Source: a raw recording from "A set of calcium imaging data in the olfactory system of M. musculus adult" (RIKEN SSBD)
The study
In vivo two-photon GCaMP imaging of sensory neurons, their axon terminals in glomeruli, and mitral/tufted cells, comparing activity during nasal airflow and during odors at several dilutions.

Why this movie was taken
It is one trial of a concentration series (amyl acetate, ethyl hexanoate, blank) and was not chosen for what it shows. A living, tracheotomized mouse is given artificial sniffing, one cycle per 0.6 s (inferred). GCaMP3 (brighter when calcium rises) is in mitral/tufted cells, probably their dendrites in glomeruli (inferred). The odor is amyl acetate 1:300, read from the file label. Stimulus times are not recorded; onset near 55 s is inferred from other sampled trials in the series, and the offset is unknown. Both panels show the same 509 x 24 µm strip, 0.66 µm per pixel. Top: gray fluorescence, lightly smoothed. Bottom: dF/F against the mean of 48-53 s, 4 µm blur: black no change, red +30%, yellow +80%, white +150% or more, blue -25%, cyan -50%. 207 frames, 0.106 s apart, each the mean of 3 scans, cover 48.0-69.8 s of a 73 s recording. There is no motion or bleaching correction, and detector offset is not subtracted, so dF/F values are approximate. No breathing trace is available.

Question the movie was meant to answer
Does fluorescence along the strip change during the trial, and if so where, when, in which direction, and with any relation to the sniff cycle?

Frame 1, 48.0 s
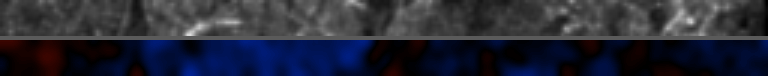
The strip probably crosses several glomeruli of the olfactory bulb, where mitral and tufted cells spread their apical dendritic tufts to receive glutamate from sensory axons. In the mouse, each glomerulus collects axons from sensory neurons expressing one receptor type, so neighbouring glomeruli can respond differently to the same odor. Here GCaMP3 reports calcium entering these dendrites through synaptic receptors and voltage-gated channels, smoothed over hundreds of milliseconds. Juxtaglomerular interneurons can inhibit both the axon terminals and the dendrites, so calcium could fall as well as rise. From other work, nasal airflow alone can drive some sensory neurons mechanically, giving a sniff-locked rhythm before any odor arrives. The trial asks how amyl acetate changes that activity.

At present the tissue is at rest, about 7 s before the inferred odor onset. Fine neuropil texture, a bright curved process and darker gaps, perhaps vessels or glomerular borders, divide the strip. The broad domain holding that process sits modestly below its own baseline mean, while the neuropil at one far end is slightly above. Such a coherent domain suggests one or more glomeruli at a low point of ongoing activity, possibly between sniffs, although a slight focus shift could mimic this and one frame cannot show rhythm.

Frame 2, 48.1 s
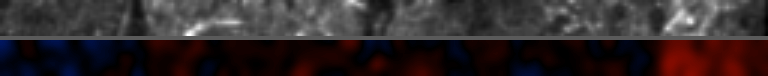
Mitral/tufted dendrites at the strip's far end, opposite the neuropil that was slightly raised before, have probably just taken in calcium. Over about 0.1 s, a domain goes from just below baseline to roughly 10-15% above it. About 70 µm of this domain lies in the strip before the strip ends, so it may belong to one mouse glomerulus, whose dendrites share input from the same sensory axons and tend to rise together. The onset is well before the inferred odor, so the likely driver is airflow or spontaneous input.

The broad domain holding the curved process returns to baseline or slightly above, while the formerly raised neuropil slips slightly below. Neighbouring territories therefore do not move in unison, as might happen if glomeruli follow the sniff at different phases. The neuropil's change is only a few percent and could be noise. Fine structure stays in place sideways; a focus shift is harder to exclude from two frames. A repeat about 0.6 s later would favour sniff-locked activity.

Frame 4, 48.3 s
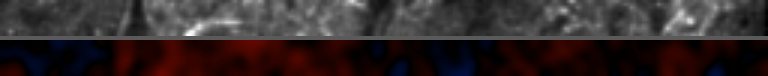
Mitral/tufted dendrites in the broad domain holding the curved process have probably taken in a little calcium, slightly after the far end. The domain, about 150 µm wide, climbs from below baseline at the start to roughly 9% above it at 48.2 s and is already easing to about 6%, ending near the dark gap that separates it from neuropil still near baseline. A rise within one territory is what shared sensory input, perhaps airflow-driven, would produce, although a width of 150 µm could include more than one glomerulus.

The far-end domain stays raised for about 0.2 s, then loses most of its signal within about 0.1 s. A fall of a tenth in brightness at this pace is within GCaMP3's reach, since its decay constant is near 150 ms when calcium starts high, though probably slower at low calcium [PMC4429559]. Calcium entry at the far end therefore remains the better reading. The broad domain peaks about when the far end begins to fall, but whether that is a true phase difference needs later cycles.

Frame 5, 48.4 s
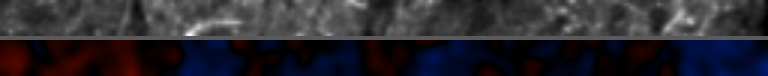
The mitral/tufted dendrites in both active domains are now clearing the calcium they took in. The broad domain holding the curved process drops within about 0.1 s from roughly 6% above baseline to about 2% below it, and the far-end domain, which rose first, also continues down, to roughly 5% below. This suits a brief burst of input followed by decay rather than a lasting rise.

Meanwhile, the neuropil at the opposite end, beyond the dark gap, goes from just below baseline to about 4% above it, rising as the others fall. Later sensory input to a glomerulus there could do this, but the change is small and could be noise. Fine structure stays in place to within about 0.2 µm, so sideways movement of the bulb, for example with the heartbeat, does not explain these swings, although a small change of depth cannot be excluded from so few frames. Whether they follow the sniff needs further cycles.

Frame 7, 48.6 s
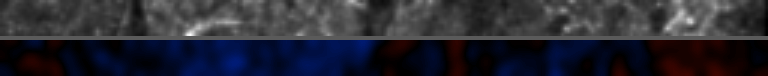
The far-end mitral/tufted dendrites brighten again, the first hint that the ongoing activity may follow the sniff. They fall to roughly 10% below baseline, together with the broad domain, then rise within about 0.1 s to a few percent above it. Their previous rise was about 0.5 s earlier, and the broad domain is now low again about 0.5-0.6 s after its first low. Both intervals are near the inferred 0.6 s cycle, as airflow-driven input arriving at different phases might produce, but one repeat cannot establish a rhythm.

The broad domain stays low for two frames while the far end is already rising, so the far end again leads. The opposite-end neuropil sinks back toward baseline. Movement of the bulb is a weaker explanation than calcium: fine structure does not shift sideways, and after tracheotomy lung breathing need not match artificial nasal airflow, so a similar period would be a coincidence or imposed.

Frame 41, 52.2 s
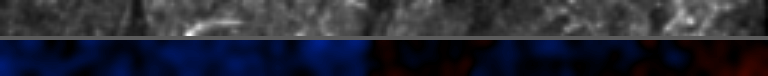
Before the inferred odor onset, mitral/tufted dendrites in two domains keep a rhythm that matches the inferred sniff cycle: their crests recur about every 0.6 s, with no shift in resting level since 48.6 s. In the latest cycle, the far-end domain brightens first, and the broad domain holding the curved process peaks about 0.1 s later. Both then dim over about 0.3 s before the far end starts up again. Swings stay within roughly 10% of baseline, and the opposite-end neuropil fluctuates only weakly and out of step.

The same order appeared at 48.1-48.3 s, so the lag between domains looks repeatable, which strengthens sniff-locked input. Glomeruli with different receptors could respond to airflow at different phases, or inhibition could delay one. In other work, GCaMP3 in mitral/tufted tufts also carries a small respiration rhythm before odor [PMC4429559]. The rhythm stops sharply at the domain borders and fine structure does not move with it, which suits calcium in particular glomeruli better than a rhythmic shift of the whole tissue.

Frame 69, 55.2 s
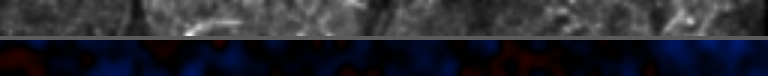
Mitral/tufted dendrites are still following the ongoing rhythm, with no added odor response up to the inferred onset near 55 s. In the latest cycle the far-end domain rises first, and the broad domain holding the curved process follows about 0.1 s later. Both are back below baseline within about 0.3 s, and their troughs lie about 0.5-0.6 s apart. Peaks and troughs stay within roughly 10-12% of baseline, much as before, so airflow-driven input remains the likeliest calcium source. Odor may not yet have reached the receptors, or these glomeruli may not respond to it.

The neuropil between these domains joins the peak weakly, while the opposite-end neuropil dips slightly at the peak and rises as the others fall, crossing the cycle nearly in opposite phase. Inhibition from juxtaglomerular interneurons or later sensory input could do that. Such local differences in timing, without sideways movement of the tissue, are hard to obtain from one shared focus shift.

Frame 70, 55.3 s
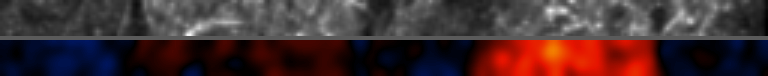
Mitral/tufted dendrites in the neuropil beside the far-end domain have just taken in far more calcium than in any earlier swing, very probably their first response to amyl acetate. Within about 0.1 s, a domain some 110-125 µm wide goes from near baseline to roughly 20-40% above it. Its sharp borders fit one large glomerulus, or two adjacent ones, whose tufts share receptor-specific sensory axons. Glutamate spillover, gap junctions and external tufted cells, known from other work, could help recruit tufts together. The timing fits the inferred onset, though a lasting response is not yet shown.

A focus shift is now an unlikely main cause: fine processes brighten almost in place, while neighbouring territories stay within their usual range. The surge coincides with the broad domain's next rise, as an odor-laden sniff might produce. The far end, which should be rising toward its usual crest of about 10% above baseline, stays just below baseline, so its airflow-driven input may already be suppressed.

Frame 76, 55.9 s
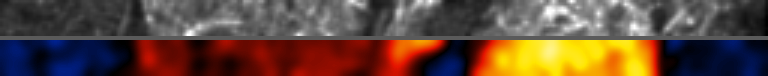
Mitral/tufted dendrites in the odor-responsive domain hold their calcium and add to it, turning the initial surge into a lasting response with a step about 0.5 s after the first. They reach roughly 60% above baseline by 55.4-55.5 s, sag slightly, then climb again from 55.8 s to about 75-80%, with brighter spots above that. Renewed odor input on the next sniff, arriving before calcium and GCaMP3 have recovered, would produce this staircase; in other work GCaMP3 in these tufts needs up to three sniffs to peak [PMC4429559].

A second territory, between this domain and the broad one, joins later. It creeps up from 55.5 s, then jumps to roughly 45% at its brightest edge with the second step. Its oblique border suggests the strip clips the edge of another glomerulus, perhaps with less sensitive receptors. The gap between the two does not join but dims a few percent, which argues against simple spread.

The broad domain dips and rises with the same timing. The far end still pulses, but its crests now stay below baseline where they used to reach about 10% above, so lateral inhibition may be holding it down. The opposite-end neuropil is about 5-8% low and has lost its rhythm for the moment.

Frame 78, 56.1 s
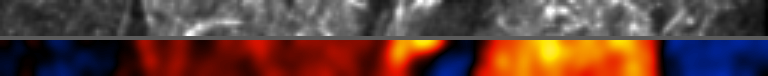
Mitral/tufted dendrites in the two odor-responsive territories now part ways, probably because they are at different points of their sniff-by-sniff response. The larger domain slips from about 77% above baseline to about 56% over 0.2 s, a sag like the one after its first step but steeper. Calcium clearance between bursts of input could produce this at a pace GCaMP3 can plausibly follow. The second territory climbs from about 45% to 60% at its brightest edge, and then holds, so its input probably arrives about 0.1 s later or lasts longer. A shared focus shift would not easily explain these opposite changes.

The far-end domain falls from slightly below baseline to about 10% below, after the larger domain's peak. That depth is no greater than before the odor, but the crest it falls from is missing: it never rose above baseline in this cycle. Lateral inhibition could suppress its airflow-driven activity in this way. The broad domain is raised by roughly 15-20%, with its rise fullest near 56.0 s and clearly above its crests before odor.

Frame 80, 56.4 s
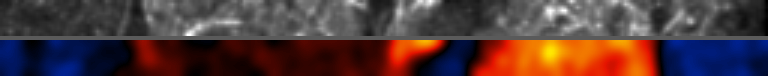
The odor-responsive mitral/tufted dendrites are between bursts of sniff-driven input, with calcium draining only partly before the next one. The larger domain falls to about 42% above baseline at 56.3 s, then regains to about 47%. That turn comes about 0.5-0.6 s after the last step began, as the next sniff would predict, although the gain is still too small to count as a new burst.

The second territory is still losing calcium as the larger one turns, from nearly 60% to about 43% at its brightest edge, consistent with input that arrives a little later. The broad domain falls within one frame from roughly 15% to 7%, then levels off. Its troughs before odor lay near 8-10% below baseline, so a weak odor response is probably lifting its floor.

The far end sinks to about 15% below baseline and turns up to about 10% below, so it keeps its timing at a lowered level, as sustained inhibition would produce. The gap beside the larger domain also stays 6-7% low and the opposite-end neuropil about 5-7% low, so suppression is not confined to the far end.

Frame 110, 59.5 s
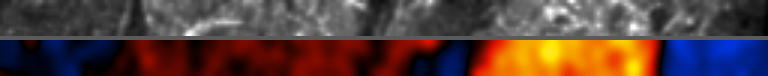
The mitral/tufted dendrites sustain the odor response selectively. About 4 s after the inferred onset, the larger domain still swings from roughly 40% above baseline at its trough to 60% at its peak, regaining that within 0.3 s, about 0.6 s after its last high. Repeated sniff-driven input probably maintains it. The second territory, however, has faded from about 60% to 15-25% at its brightest edge and pulses only weakly, suggesting adaptation or growing inhibition there.

The broad domain still cycles, from near baseline to about 15%. Its troughs stay some 10% above those seen before odor, so its raised floor persists. The far end has sunk further: it now moves only between about 15% and 22% below baseline, so its crests have fallen even more than its troughs and its rhythm has shrunk. The gap beside the larger domain also stays about 6% low, while the opposite-end neuropil has recovered toward baseline. That favours local suppression over uniform bleaching; in other work, suppression of some mitral/tufted glomeruli grows with excitation of others [PMC11908152], as lateral inhibition would predict.

The far end turns slightly before the broad domain, echoing the pre-odor order.

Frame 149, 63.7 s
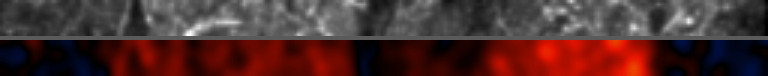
The odor response in the mitral/tufted dendrites breaks off near 61.5-62 s, so odor input has probably ended. The larger domain's peaks decline slowly to about 50% at 61.3 s, then fall to about 25% by 63.1-63.7 s, with troughs near 11%. Several neighbours change within the same second. The opposite-end neuropil, quiet until now, fires three bouts near 61.5, 62.1 and 62.7 s, each about 20% above baseline, as an OFF response or release from inhibition would; glomerular OFF responses are known but rare [PMC3578271]. The broad domain dips to about 7% below baseline at 61.8 s, then resumes with crests near 24%, larger than during odor.

The far end had reached 25% below baseline at 61.7 s. Its crests then climb to near baseline while its troughs ease to about 18% below, and the gap beside the larger domain recovers too. Suppression is thus easing as the odor response fades, as lateral inhibition would predict. The second territory is back near baseline.

The rhythm is staggered: the far end and larger domain crest first, the broad domain about 0.1 s later, and the opposite-end neuropil about 0.1-0.2 s after that. Glomerulus-specific sniff phases could produce this.

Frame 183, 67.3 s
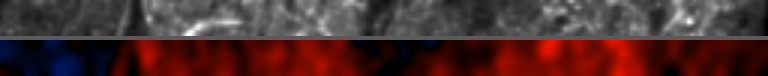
The odor-responsive mitral/tufted dendrites have nearly finished their odor response, leaving the sniff-like rhythm on a slightly raised floor. The larger domain now cycles between roughly 10% and 18-20% above baseline, its crest a little lower than at 63.7 s, while the second territory stays near baseline and dips just below it. Indicator decay alone should not leave a remnant this long; lingering odor, afterdischarge or slow drift fits better.

The far end now crests about 8% above baseline and sinks to about 10-13% below it. Both limits match those seen before odor, so its suppression has lifted and its airflow rhythm has returned to full size. The crests and troughs recovered together, which suggests the inhibition was sustained rather than confined to one sniff phase.

The broad domain swings from about baseline to a little over 20%, more than before odor, so airflow drive there seems intact and perhaps enhanced. The larger domain and far end again crest before it, with the opposite-end neuropil last, so the stagger persists after the odor response fades. That favours rhythmic airflow over odor as its cause.

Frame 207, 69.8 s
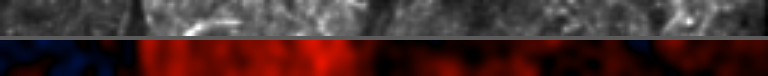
The mitral/tufted dendrites have now almost finished their odor response, while the rhythm goes on. The larger odor-responsive domain now moves only between about 3% and 8-10% above baseline, and the second territory swings slightly to either side of it. This continued loss weakens slow drift as the explanation I offered for the remnant at 67.3 s; lingering odor or afterdischarge fits better.

The far end drops to about 12% below baseline, as deep as before odor, then recovers in one frame as the larger domain brightens. The broad domain follows 0.1 s later, jumping from near baseline to 15-17% after a fall spread over about 0.3 s. A fast rise and slower fall suit bursts of calcium entry. The opposite-end neuropil is highest while the broad domain falls, so the stagger holds.

Overall, the odor response is local and lasting, whereas the 0.6 s rhythm occurs with or without it. The period equals the inferred sniff cycle and the rhythm keeps to particular domains, so sniff-locking is likely, but without a breathing trace it remains unproven.

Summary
Mitral/tufted dendrites collect glutamate from sensory axons in glomeruli, and GCaMP3 reports the resulting calcium. From 48 to 55.2 s, two domains cycle every 0.60 s, within about 10% of baseline, probably driven by airflow. At 55.3 s one domain 110-125 µm wide, probably one large glomerulus or two adjacent ones, rises about 30% within about 0.1 s. It climbs in a second step to about 77% by 55.9 s, as successive odor-laden sniffs would produce when calcium clears only partly between them. A second territory joins from 55.5 s, reaches about 60% at its brightest edge, and has largely faded by 59.5 s. The main response keeps pulsing and declines slowly, then breaks off near 61.5-62 s, probably because odor ends, leaving a remnant that fades by 69.8 s. During odor the far end is held down, sinking to 25% below baseline by 61.7 s, possibly through lateral inhibition, and then recovers. As the response breaks off, the opposite-end neuropil fires three bouts of about 20%, and the broad domain's rhythm grows.

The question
The movie answers most of it. Fluorescence rises abruptly in one domain at 55.3 s and next to it from 55.5 s, with sharp borders; the gap between them dims by about 5%. The far end falls in both crests and troughs (crests from +10% to -15%), and recovers after 62 s. The blank trial of the series shows the same resting rhythm but none of these changes, while weaker amyl acetate trials repeat them, so attribution to odor is strong. The odor pulses recur every 0.6 s, in step with a rhythm already present in the far and broad domains and, at only about 3%, at the same site. The tissue shows no sideways movement above about 0.1 µm at this rhythm, and the swings stop at domain borders, so calcium is the better reading. Small changes of depth are not excluded, and without a breathing trace sniff-locking is likely but unproven.

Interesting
1. The second territory starts later and fades earlier than its neighbour. It starts near 55.7-55.8 s at all three amyl acetate dilutions, which speaks against slow accumulation at insensitive receptors, and ethyl hexanoate drives it far more strongly, so it is probably a separate glomerulus. The timing is fairly sure, the cause a guess. Imaging sensory terminals, then blocking inhibition locally, would separate late input from early inhibition.

2. The far end is suppressed throughout odor: its level sinks, its rhythm shrinks by about half, and both return afterwards. Sustained lateral inhibition fits; in other work suppression grows with excitation of other glomeruli [PMC11908152]. Confidence is high for the decrease, moderate for inhibition, because weaker sensory input would look alike. Imaging sensory terminals and blocking GABA receptors would test it.

3. Near 61.5-62 s the opposite end fires and the broad domain's rhythm then exceeds its pre-odor size; both recur at weaker dilutions. Release from inhibition or an OFF response could cause this. Confidence is high for the event, low for the mechanism. Varying odor duration should move it if odor offset triggers it.

